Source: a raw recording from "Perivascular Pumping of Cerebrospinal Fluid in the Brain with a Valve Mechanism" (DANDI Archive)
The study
The authors imaged penetrating branches of the middle cerebral artery in living mice by two-photon microscopy, at 0 and 100 µm depth, with whisker air puffs to study the blood-flow response to neural activity. They ask how arterial wall motion could move cerebrospinal fluid along the spaces around these vessels.

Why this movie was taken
It is one of many recordings in the collection, not chosen for what it shows, and may be uneventful. It is recording 1 of mouse 305 (male C57BL/6JRj, 99 days old), at the upper plane, 0 µm. FITC dye in the blood (910 nm excitation) makes vessel lumens bright, so their width reports vessel diameter; the vessel wall and surrounding fluid are not labelled. Single grayscale panel: the round profile near the centre is the penetrating artery in cross-section, with other vessels around it. Baseline 0-30 s, air puffs 30-60 s, no stimulus 60-97 s (protocol timing). There are 175 frames, each averaging 33 raw frames (about 0.6 s), so heartbeat pulsation is not resolved. Contrast is fixed; motion and bleaching are uncorrected; comb-like edges are a scan artefact. The scale is not recorded and the picture may be rotated or mirrored.

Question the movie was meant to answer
Does the artery's diameter change over the recording, and if so, how does this relate in time to the air puffs?

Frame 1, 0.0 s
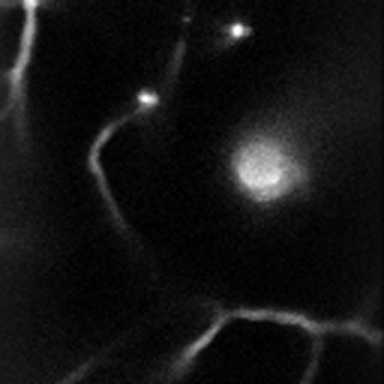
The penetrating artery carries blood from the pial branches of the middle cerebral artery down into the cortex, and here it is cut across, so FITC plasma fills a roughly round lumen. A fainter shoulder on one side is probably the vessel bending or branching just out of focus. Around it run thin capillary-like vessels, about a fifth of its width, some fading as they leave the focal plane; the two compact bright spots are probably similar vessels running along the optical axis. The dark surroundings hold what the dye does not label: smooth muscle, perivascular space, astrocyte endfeet and neurons.

In such arteries, ringed smooth muscle holds partial tone against blood pressure. Work elsewhere shows that active neurons and endothelial signals relax it within a second or two, widening the lumen, while slow spontaneous vasomotion, near 0.1 Hz, continues without stimulation. Whisker puffs from 30 s will test the evoked response. Wall movement matters because it could displace cerebrospinal fluid in the surrounding space, which is only inferred here.

At this moment, the artery is unstimulated, open and perfused. One frame sets its reference width but cannot show how much tone it holds or whether it is already oscillating.

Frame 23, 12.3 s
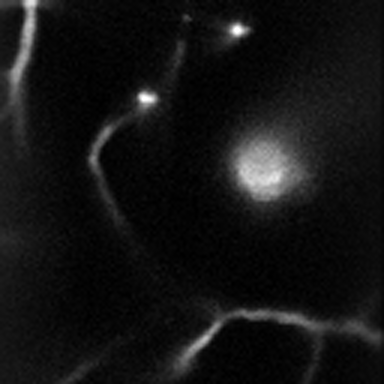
The penetrating artery holds a steady resting tone: its lumen keeps the same width and outline through these first 12 s of baseline, with no clear dilation or constriction. Any vasomotion here is therefore too small to see by eye, or falls between the sampled moments.

The more variable vessel is the curved capillary beside it. Its plasma signal breaks into patches near 2 s, brightens at the bend near 4 s, becomes continuous again, shows a dark gap near 10 s, and is continuous but dimmer now. Neighbouring vessels stay steady, so a shift in focus is an unlikely cause. Red cells exclude FITC, so the capillary is probably carrying uneven trains of cells and plasma. Because each frame averages about 0.6 s, fast-moving cells would blur together; a visible gap suggests that cells slowed or paused briefly. Such irregular flow is common in cortical capillaries and needs no change in arterial diameter.

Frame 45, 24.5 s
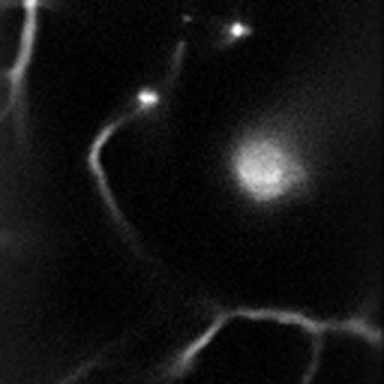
The penetrating artery still holds its resting tone. Its lumen keeps the same width and outline to 24.5 s, with the puffs not yet begun, and single frames scatter by only about 1% with no 0.1 Hz rhythm standing out. Any vasomotion is therefore probably very small here, although 24 s would hold only two or three cycles.

The red cells in the curved capillary come almost to a stop at 15.1 s, for roughly a second and a half. At 14.5 s the plasma breaks into dim beads around the bend; at 15.1 s it stands as four separate pockets with nearly black gaps; and at 15.6 s the two pockets nearest the bright spot are still in almost the same places while the column refills behind them. Pockets that keep their positions and edges through a 0.6 s average mean that the cells barely advanced. By 16.2 s the plasma column is continuous again, and it stays nearly so through 24.5 s. Because the artery and neighbouring capillaries do not change with it, the cause is probably local, such as a dense red-cell train or a white cell briefly blocking passage, though neither cell is identified here. This stall belongs to the unstimulated baseline, so similar events later should not by themselves be read as a puff response.

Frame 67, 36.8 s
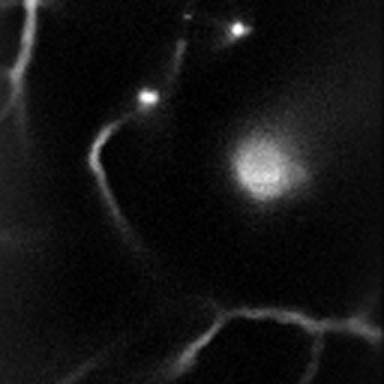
The penetrating artery shows no response to the first 7 s of whisker puffs. Its lumen averages within about 1% of baseline from 30 to 36.8 s, and focus is nearly steady for most of this window, so a sustained dilation of more than about 2% is unlikely. In awake mice, whisker puffs usually begin to dilate penetrating arterioles after 1 to 3 s, but about a quarter of trials gave no dilation (PMC7758506). This artery may therefore have failed to respond on this trial, or it may feed cortex only weakly driven by the stimulated whiskers.

The curved capillary flows evenly before the puffs, but at 30.7 s its plasma column dims by about a fifth to a half and looks uneven for a single frame, then recovers by 31.2 s. The artery and neighbouring vessels stay in place and keep their brightness, so movement is an unlikely cause. A passing group of red cells, which exclude the dye, fits better, as it did in baseline. One such frame near puff onset is not evidence of neurovascular coupling.

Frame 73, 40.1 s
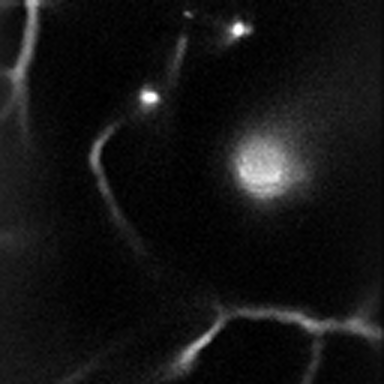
The penetrating artery still shows no dilation about 10 s into the puff period. Its main lumen averages about 1% below its baseline width from 36.8 to 40.1 s, so a large evoked relaxation that is merely slow to build now looks less likely too.

The curved capillary carries a sudden excess of red cells, or a slowed group of them, at 40.1 s: within one frame its plasma signal falls by about 40% at the bend and by more at its end beside the bright spot. The tissue is also shifting in depth, but more slowly. Over the preceding few seconds the thin segment beyond that spot has sharpened and brightened by about a quarter, while the artery's faint shoulder has weakened slightly. These focus-sensitive vessels hardly change in the step in which the capillary dims, so the shift does not explain the dimming. The branch below the artery does brighten in that step, perhaps because its own plasma content varies. Body movement or slow swelling of the tissue could cause the depth shift, but neither is seen here. From now on, small apparent changes in the artery's outline have to be read against this shift.

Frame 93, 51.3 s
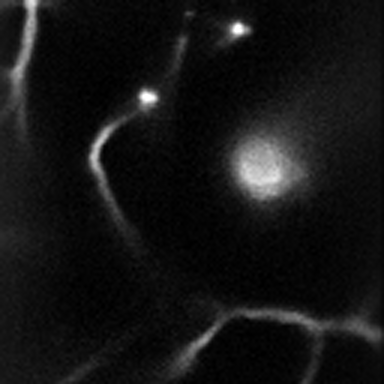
The penetrating artery still shows no dilation 21 s into the puff period. Its main lumen stays at or slightly below its baseline width through 51.3 s, so a large sustained relaxation of its smooth muscle is now unlikely too. The apparent narrowing, 1 to 2%, appeared together with the shift in depth and need not be a constriction.

The curved capillary regains a continuous plasma column by 40.7 s and mostly keeps it through 48.5 s. Flow then halts: at 49.1 s the stretch between the bend and the bright spot is dark, ending bluntly against bright plasma, and this edge stays in the same place at 49.6 and 50.2 s. By 50.7 s the stretch has refilled. An edge fixed for about 1.7 s means that the cells were nearly stationary, with a long plasma pocket held behind a dark stretch that probably contains packed red cells or a white cell. The pocket is also brighter than the usual flowing column, as expected when plasma stands still instead of blurring with passing cells. The neighbouring vessels keep their focus across these frames, so tissue tilt does not explain the gap. A comparable halt occurred in baseline, so this is not evidence of a puff response.

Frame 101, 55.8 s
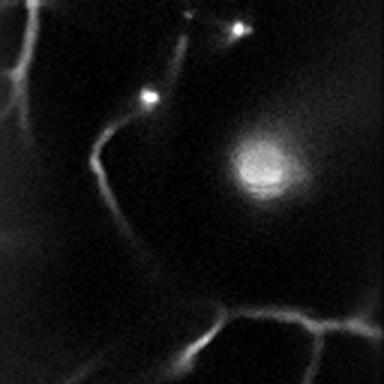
The penetrating artery still keeps its tone almost 26 s into the puff period: its main lumen has about the same width from 51.3 to 55.8 s, with no progressive dilation. The ridged lower margin is a scan artefact that makes that edge less reliable, so a change of one or two percent remains possible.

The curved capillary carries plasma with a varying share of red cells. Its column is continuous in most frames but dims briefly at 52.4 s, then near the bright spot at 55.2 s and around the bend at 55.8 s. Unlike the halt at 49.1 to 50.2 s, these changes are gradual along the vessel and leave no fixed edge, so the cells are probably still moving. A small depth shift does occur just before, because the thin segment beyond the spot and the branch below the artery brighten between 54 and 55.2 s. It is unlikely to explain the dimming at the bend, since those vessels hold steady between 55.2 and 55.8 s while the bend loses about a third of its signal. A passing group of red cells is the better explanation. It is no evidence that the puffs changed the capillary's flow or calibre.

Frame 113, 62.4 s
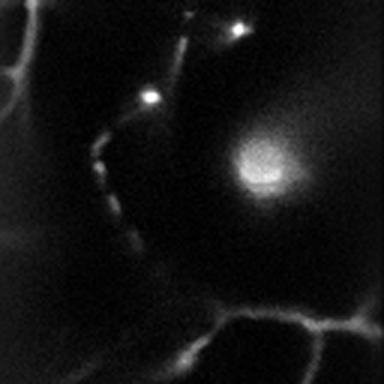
The red cells in the curved capillary nearly stop about 2 s after the puffs end. The vessel carries a continuous plasma column at 61.3 s, but by 62.4 s it is broken into at least four short plasma pockets separated by dark gaps, probably red cells in single file. Moving cells would smear over the 0.6 s average, so gaps this distinct mean they barely advanced. A briefer interruption came at 60.2 s, when the column ended bluntly short of the bright spot before refilling by 61.3 s.

A downstream plug, such as a white cell, could cause the stall, but none is identified. The branch below the artery also turns patchier, so slowing may be shared, though a small tilt could contribute. Similar beading at 14.5 s, before any stimulation, argues against reading this as a puff-offset effect.

The penetrating artery keeps its width through the end of stimulation, with no visible dilation or rebound constriction, so arterial narrowing does not visibly explain the stall.

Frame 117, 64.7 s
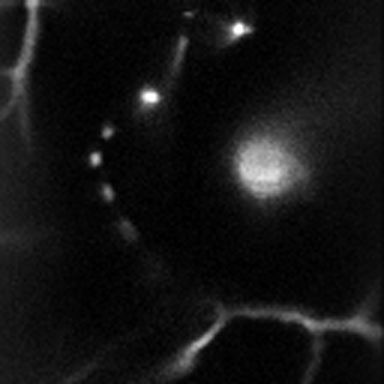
The red cells in the curved capillary stay almost stopped, then creep along the vessel as a single intact train. From 62.4 to 63.0 s four plasma pockets hold nearly the same places. By 63.6 s they edge slightly away from the bright spot. They then reverse, and by 64.7 s all have moved toward it, by about one pocket length in a second. The bright spot itself stays put, so this is movement inside the lumen rather than tissue drift. Matching spacing makes it likely that these are the same pockets, not replacements.

A hesitant reversal suggests that little pressure difference remains across this segment, probably because resistance or a partial plug in a connected vessel has changed the balance. A rigid plug within the segment would fit less well. The branch below the artery regains a continuous column by 63.0 s, so the shared slowing I suggested was brief at most.

The penetrating artery keeps its width, with no delayed post-stimulus response visible.

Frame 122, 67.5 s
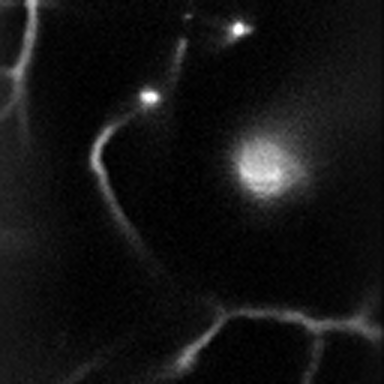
The stalled red cells in the curved capillary creep a little further, then flow resumes abruptly. Through 65.8 s the same four plasma pockets edge toward the bright spot, keeping their order and roughly their spacing, by much less than a pocket length. By 66.3 s, one frame later, they have merged into a continuous column, and it stays continuous through 67.5 s. The near-standstill therefore lasted about 3.5 s.

At 66.3 s the stretch next to the bright spot is still dark, and it fills by 66.9 s. This fits the train being flushed out in the direction it had been creeping. The column looks somewhat dimmer than the brightest pocket, so it probably blurs fast cells with plasma rather than holding plasma alone.

So sudden a release suggests a plug, perhaps a white cell, clearing from a connected vessel, though none is seen. The artery and its neighbours do not visibly change, so arterial dilation is an unlikely trigger.

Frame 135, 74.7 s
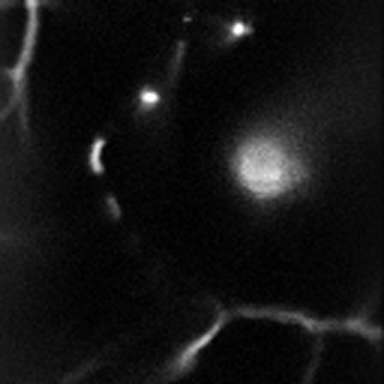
The red cells in the curved capillary flow freely for several seconds, then stop again. The plasma column mostly runs unbroken from 66.9 to 73.6 s, apart from a step in brightness below the bend at 68.6 s and a dark stretch next to the bright spot at 71.9 s, both lasting about a frame and probably uneven cell packing. At 74.1 s a bright pocket is already set off at the bend, and by 74.7 s only two separate plasma pockets remain. Their crisp ends mean the cells hardly moved during that frame, and tissue drift would not cut such edges. The pocket at the bend outshines the earlier column, which supports the idea that the flowing column was a blur of cells and plasma.

The long dark stretches probably hold tightly packed red cells, or a white cell. The pocket pattern differs from 62.4 s, so this is probably a new train. In other mouse cortex, a subset of capillaries stalls repeatedly while most do not, and most stalls last under 8 s (PMC10495839). This one may be similarly prone, perhaps through narrowness or weak driving pressure.

The penetrating artery shows no constriction as the stall begins, nearly 15 s after the puffs.

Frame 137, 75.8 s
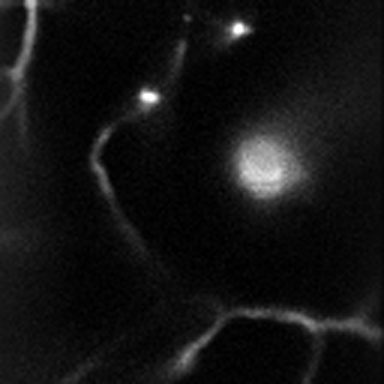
The red cells in the curved capillary start moving again within about a frame, so this stall, already visible at 74.1 s, lasted only about a second, against about 3.5 s for the one at 62.4 s. At 75.3 s the two plasma pockets have given way to a continuous column that is still brightest at the bend, where the larger pocket had sat. This probably means the pocket held still for part of that frame's average and then moved off. Its brightness tails toward the bright spot while its other end stays put, hinting at flow toward the spot, as in the earlier restart. By 75.8 s the column is dimmer and more even, as expected when fast red cells and plasma blur together.

So quick a recovery favours a passing dense train or a briefly lodged cell over lasting blockage, though neither is identified. The penetrating artery's outline looks about 3% wider at 75.3 and 75.8 s than a few seconds earlier, which only brings it back to its baseline width. Its shoulder brightens and the thin segment beyond the spot fades around the same time, so a small shift in depth is the likelier explanation. A brief dilation of that size accompanying the restart cannot be ruled out, but the movie does not show one clearly.

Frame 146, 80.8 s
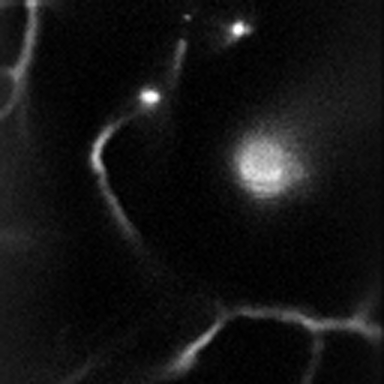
The curved capillary mostly flows after its stall, but not without a break. At 76.4 s its plasma column ends short of the bright spot, leaving a dark stretch, and by 76.9 s that stretch has largely refilled, so another dense group of red cells probably passed or paused there within a frame. From then to 80.8 s the column is continuous, with no separated pockets, and red cells are probably moving fast enough to blur with plasma. The column brightens at 76.9 s, falls to about half that at 78.0 s and brightens again at 79.2 s, probably because the ratio of plasma to red cells keeps varying. That would fit uneven delivery of cells from an upstream branch, which may also be what makes this vessel prone to stalling.

At 80.8 s the thin segment beyond the bright spot sharpens while the artery's shoulder stays weak, so a small depth shift may contribute there.

The penetrating artery shows no sustained delayed dilation or constriction to about 21 s after the puffs.

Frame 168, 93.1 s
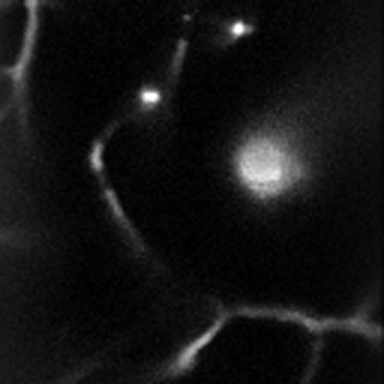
The red cells in the curved capillary stop for about two seconds near 85 s and slow sharply again at 93.1 s. The plasma column is continuous but dim at 83.1 s. At 84.7 s a notch appears just below the bend, and from 85.3 to 86.4 s it is a dark gap between two long, bright plasma pockets. The gap and the far end of the lower pocket move by less than the gap's own width over those three frames, so the train is nearly stationary. Its dark break is short, probably one cell or a few packed together, while the pockets on either side are long, unlike the four short pockets at 62.4 s. This is therefore probably a different train. By 87.0 s the column has joined up again, and it is mostly smooth to 91.4 s.

At 93.1 s it breaks into a bright pocket at the bend and another below it. The gaps are dim rather than black, so cells may be creeping, or they stopped partway through the frame.

Such interruptions occurred before, during and after the puffs, which favours an intrinsic tendency of this capillary to stall. The penetrating artery shows no late dilation to 33 s after the puffs, and its lumen does not visibly change with either interruption.

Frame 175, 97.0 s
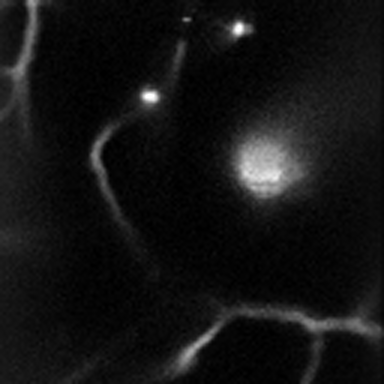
The red cells in the curved capillary regain steady flow within about one frame. The two plasma pockets at 93.1 s have become a continuous column by 93.7 s, brightest at the bend, and no distinct pockets return in the frames through 97.0 s. So quick a recovery favours a brief slowing or partial halt, perhaps a dense cell train passing, over a lasting plug. The modest dimming at 97.0 s probably reflects more red cells or a small focus change.

The penetrating artery ends the recording looking slightly narrower, by about 3%, than in baseline. This built up slowly, in step with the shift in tissue depth and mainly on the shoulder side and the ridged lower margin, so it is probably a change of viewed section rather than constriction. Its smooth muscle did not measurably relax at the start of the puffs and showed no step when they ended, so no diameter change can be tied to stimulation. Changes of one or two percent and heartbeat pulsation remain untested, so small wall movements that could displace cerebrospinal fluid are not excluded. The clear dynamics here were the capillary's intermittent stalls, which began before stimulation and had no consistent arterial counterpart.

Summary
The penetrating artery carries blood from the brain surface into the cortex, and tone in its smooth muscle sets the lumen width. Relaxation would widen the lumen and could move fluid around the wall, though neither wall nor fluid is labelled here. The artery did not widen during baseline (0-30 s), puffs (30-60 s) or recovery (to 97 s). From about 36 s the tissue shifted slowly in depth, and the artery's outline came to look about 3% narrower, mainly on its shoulder and lower sides.

The curved capillary was more active. It usually carried a continuous plasma column, in which moving red cells and plasma blur together. It broke into patches or gaps near 2-4 and 10 s and nearly stopped at 15.1 s, all before stimulation. During the puffs it halted from 49.1 to 50.2 s. After them, from 62.4 s, its plasma pockets nearly stopped for about 3.5 s, crept back and forth, and became a continuous column by 66.3 s. Further stalls followed at 74.1-74.7 s and 84.7-86.4 s, with a shorter interruption at 93.1 s. None had a clear matching change in the artery.

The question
The artery shows no measurable diameter change related to the puffs. Over the first 7 s of stimulation, when focus was nearly steady, its lumen averaged within 1% of baseline, and a sustained widening of about 2% should have been detectable. Later the slow apparent narrowing follows the depth shift and shows no step at puff offset, so it should not be read as constriction. A brief return to baseline width near 75 s also coincides with a change in focus.

The method can find a response when there is one: under the same protocol an artery in another mouse widened by about 14%, peaking 5 s after the puffs began, and in recording 3 from this mouse what looks like the same artery widened by about 4-5%, peaking 7-8 s after onset. The lack of a response here may therefore be variation between trials; in awake mice about a quarter of puff trials gave no arteriolar dilation (PMC7758506). Changes under 2%, changes hidden by the later depth shift, and heartbeat pulsation remain untested, and one recording cannot show whether the puffs activated this cortex.

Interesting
1. The curved capillary stalls repeatedly, before, during and after the puffs. In other mouse cortex a subset of capillaries stalls repeatedly, and stalling is less common around large arterial dilations (PMC10495839). This vessel may be prone to cell plugging or weakly driven. I am confident that flow is interrupted but unsure why. Labelling white cells and platelets, with fast line scans over longer recordings, would test this.

2. The stalled train reversed: it edged away from the bright spot by 63.6 s, then moved toward it by about one pocket length by 64.7 s, while the spot stayed bright. Pressure at the two ends may be nearly balanced, with the spot perhaps a separately fed vessel. The reversal is clear; the explanation is a guess. Tracing the connections in a z-stack and measuring red-cell velocity in adjoining vessels would help.

3. The tissue's depth shift begins several seconds into the puffs and does not fully reverse. Body movement or slow swelling could cause it, or it may be unrelated drift; my confidence is low. It does not explain the capillary's flow: the thin segment beyond the spot was at its sharpest during the 62-66 s stall but not during the one at 74.7 s, and frame by frame it varied largely independently of the capillary's brightness at the bend. Body-motion records with fast volumetric imaging would separate these causes.

